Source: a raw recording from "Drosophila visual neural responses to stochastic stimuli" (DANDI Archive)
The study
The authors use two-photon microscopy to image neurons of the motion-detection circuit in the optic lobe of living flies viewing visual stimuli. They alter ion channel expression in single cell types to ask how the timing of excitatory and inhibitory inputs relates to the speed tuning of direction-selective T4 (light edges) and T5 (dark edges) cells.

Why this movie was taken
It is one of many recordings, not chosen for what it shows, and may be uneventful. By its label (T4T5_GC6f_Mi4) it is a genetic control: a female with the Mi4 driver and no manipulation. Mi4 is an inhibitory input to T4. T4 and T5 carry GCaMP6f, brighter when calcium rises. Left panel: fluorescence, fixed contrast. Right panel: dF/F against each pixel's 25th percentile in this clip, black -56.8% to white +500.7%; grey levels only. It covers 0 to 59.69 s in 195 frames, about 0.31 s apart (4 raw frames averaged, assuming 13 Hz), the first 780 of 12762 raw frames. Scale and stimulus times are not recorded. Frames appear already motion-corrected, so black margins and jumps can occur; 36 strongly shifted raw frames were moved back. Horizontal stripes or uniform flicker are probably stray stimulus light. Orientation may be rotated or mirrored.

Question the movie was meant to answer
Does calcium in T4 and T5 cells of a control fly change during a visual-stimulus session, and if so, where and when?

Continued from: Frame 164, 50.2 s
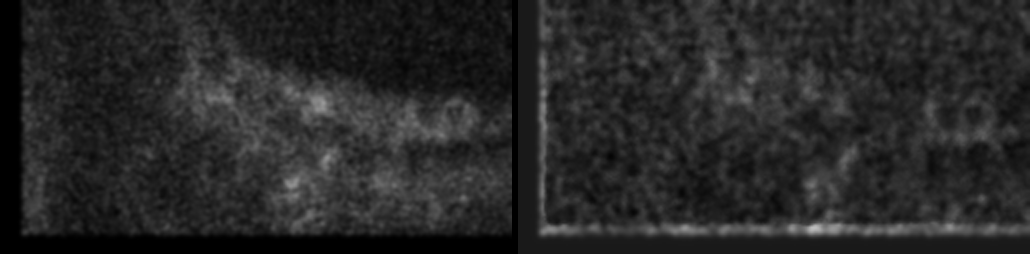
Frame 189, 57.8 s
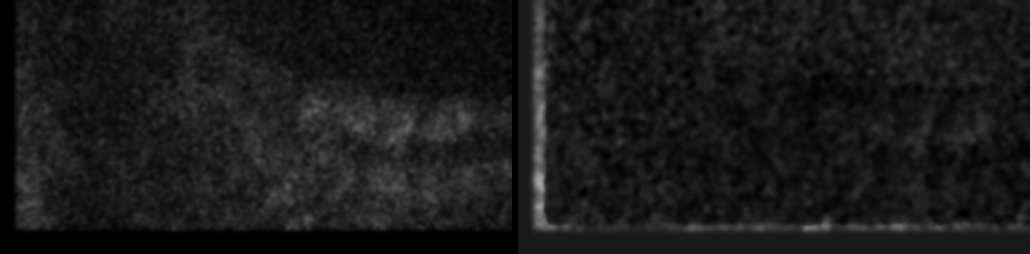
T4/T5 neurites settle back into a quiet period, and no fifth wave appears. The small lower-band puncta mostly fade by 51.4 s, while a patch where the upper band meets the oblique arm stays raised. It shrinks to a small tip by 52.6 s and is nearly gone by 54.2 s, without passing activity to its neighbours. Neurites in nearly the same place also stayed active for about 2 s after the second wave had crossed the lower band, and both episodes came as the background light had fallen. Recurrence at one site favours local calcium entry, perhaps a late response linked to the dark screen, although two cases cannot establish that.

A ring at the outer end of the upper band is raised at 50.2 and 51.4 s, then breaks up as the patch shrinks. It is probably labelled neurites around an unlabelled process. Its similar timing leaves room for a small change of depth as well.

From 54.2 s both bands and their gap remain recognisable near baseline under low, steady background light. The screen is probably dark and still, and the T4/T5 cells are quiet. The inner end's punctum has blurred, so weak signals there could be missed.

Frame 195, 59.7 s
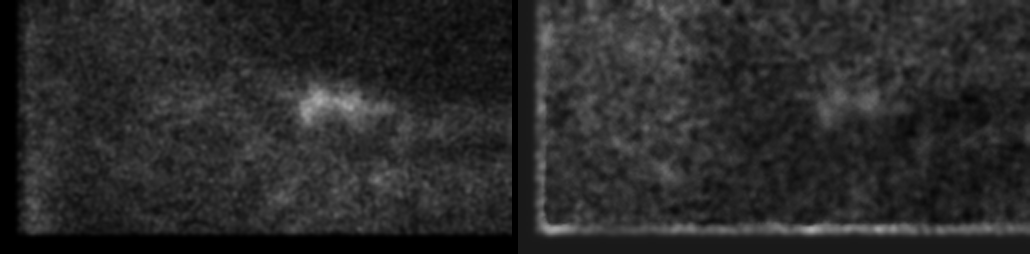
T4/T5 neurites are probably starting another wave as the clip ends. Neuropil away from the bands, on the side where the second wave began, rises as an oblique streak at 58.8 s and strengthens by 59.1 s. The field margin holds nearly still to that point, so calcium entry is more likely than sideways drift. At 59.4 s the upper band's inner end brightens, and by 59.7 s its signal is nearly three times that at 58.8 s. Both sites also took part in the start of the first wave and in the second, so an edge may be entering the same receptive fields again, though no advance along either band is visible yet.

Background light climbs across the whole field from about 58.2 s, as it did at the start of the first and third waves. A light edge, and therefore T4, is the likeliest cause, but the stimulus is not recorded. The even rise in unlabelled tissue is probably this stray light rather than defocus.

The margin shifts from 59.4 s and the outer upper band dips slightly below baseline, so movement may contribute to the inner end's jump. Its dF/F is more modest than its raw brightness, as expected of neurites that are bright at rest.

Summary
T4 and T5 cells compute local motion. T4 combines fast excitation with offset inputs, including inhibition from Mi4, and both types send axons to direction-sorted lobula plate layers. Here GCaMP6f reported calcium in two bands of T4/T5 neurites, probably neighbouring layers, though the movie cannot confirm that.

Activity was weak and local until about 10 s, when part of the upper band brightened. From 12.0 to 15.1 s an active zone travelled from dim neuropil toward the bands and outward along both. A second outward wave (24.3 to 27.4 s) was strongest in the lower band, and a separate site near the bands stayed active to 28.3 s. Two inward waves (33.2 to 36.9 s and 46.2 to 49.5 s) were carried mainly by the upper band. A fifth was probably starting at 58.8 s.

The background outside labelled tissue, probably stray screen light, rose from about 9 to 14 s, fell from 22 to 26.5 s, rose from 33.5 to 39.5 s, fell from 47 to 51 s and rose again from 58 s. Four other flies show the same cycle at nearly the same times, so it follows the stimulus. Each wave came with one of these changes, and the T4/T5 cells were mostly quiet while the light was steady. Movement mixed with some events, but the quiet from 39.5 to 45 s was not a loss of focus.

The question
Largely answered. Calcium very probably changes, as brief waves along the two bands and in neuropil beyond their inner ends. The best evidence is 24.3 to 26.5 s, 33.2 to 35.4 s and 46.2 to 47.4 s, when activity progressed while tissue already in view stayed recognisable. The first wave (13.8 s) is nearly as secure, because the second retraced its path; the black strip beside it came from moved-back frames. Of the frames above, 26.5 s shows lower-band dominance, 36.0 s the third wave ending and 59.7 s a likely new onset. The timing with screen light strongly suggests visual responses, with light edges in the first, third and fifth waves (probably T4) and dark edges in the second and fourth (probably T5). Stray light is not a stimulus record, however, and Mi4's contribution needs a manipulated fly.

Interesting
1. Band dominance changed with travel direction. Peak summed signal in the upper band was about 1.4 and 0.5 times that in the lower for the two outward waves, but about 3 and 9 times for the inward ones. The bands may be layers with opposing preferences. Confidence is moderate, because the outward first wave also drove the upper band strongly. Test: present light and dark edges in many directions and map tuning in each band, with layer markers.

2. The inner upper band decayed more slowly, with half-times of about 0.6 to 2.5 s across the four waves, against 0.3 to 0.9 s farther out. Lingering calcium or continued input could explain this. Confidence is low to moderate, since frames are 0.31 s apart and movement may contribute. Test: compare decay after identical brief edges, with a calcium-insensitive reference fluorophore.

3. In both travel directions the wave with brightening light was two to three times larger than the one with dimming light. T4 may respond more than T5 here, or more T4 terminals may lie in this plane. Confidence is low: there is one wave of each kind per direction, and another control fly brightened most near 48 s, as its screen dimmed. Test: repeat matched light and dark edges and label T4 and T5 separately.

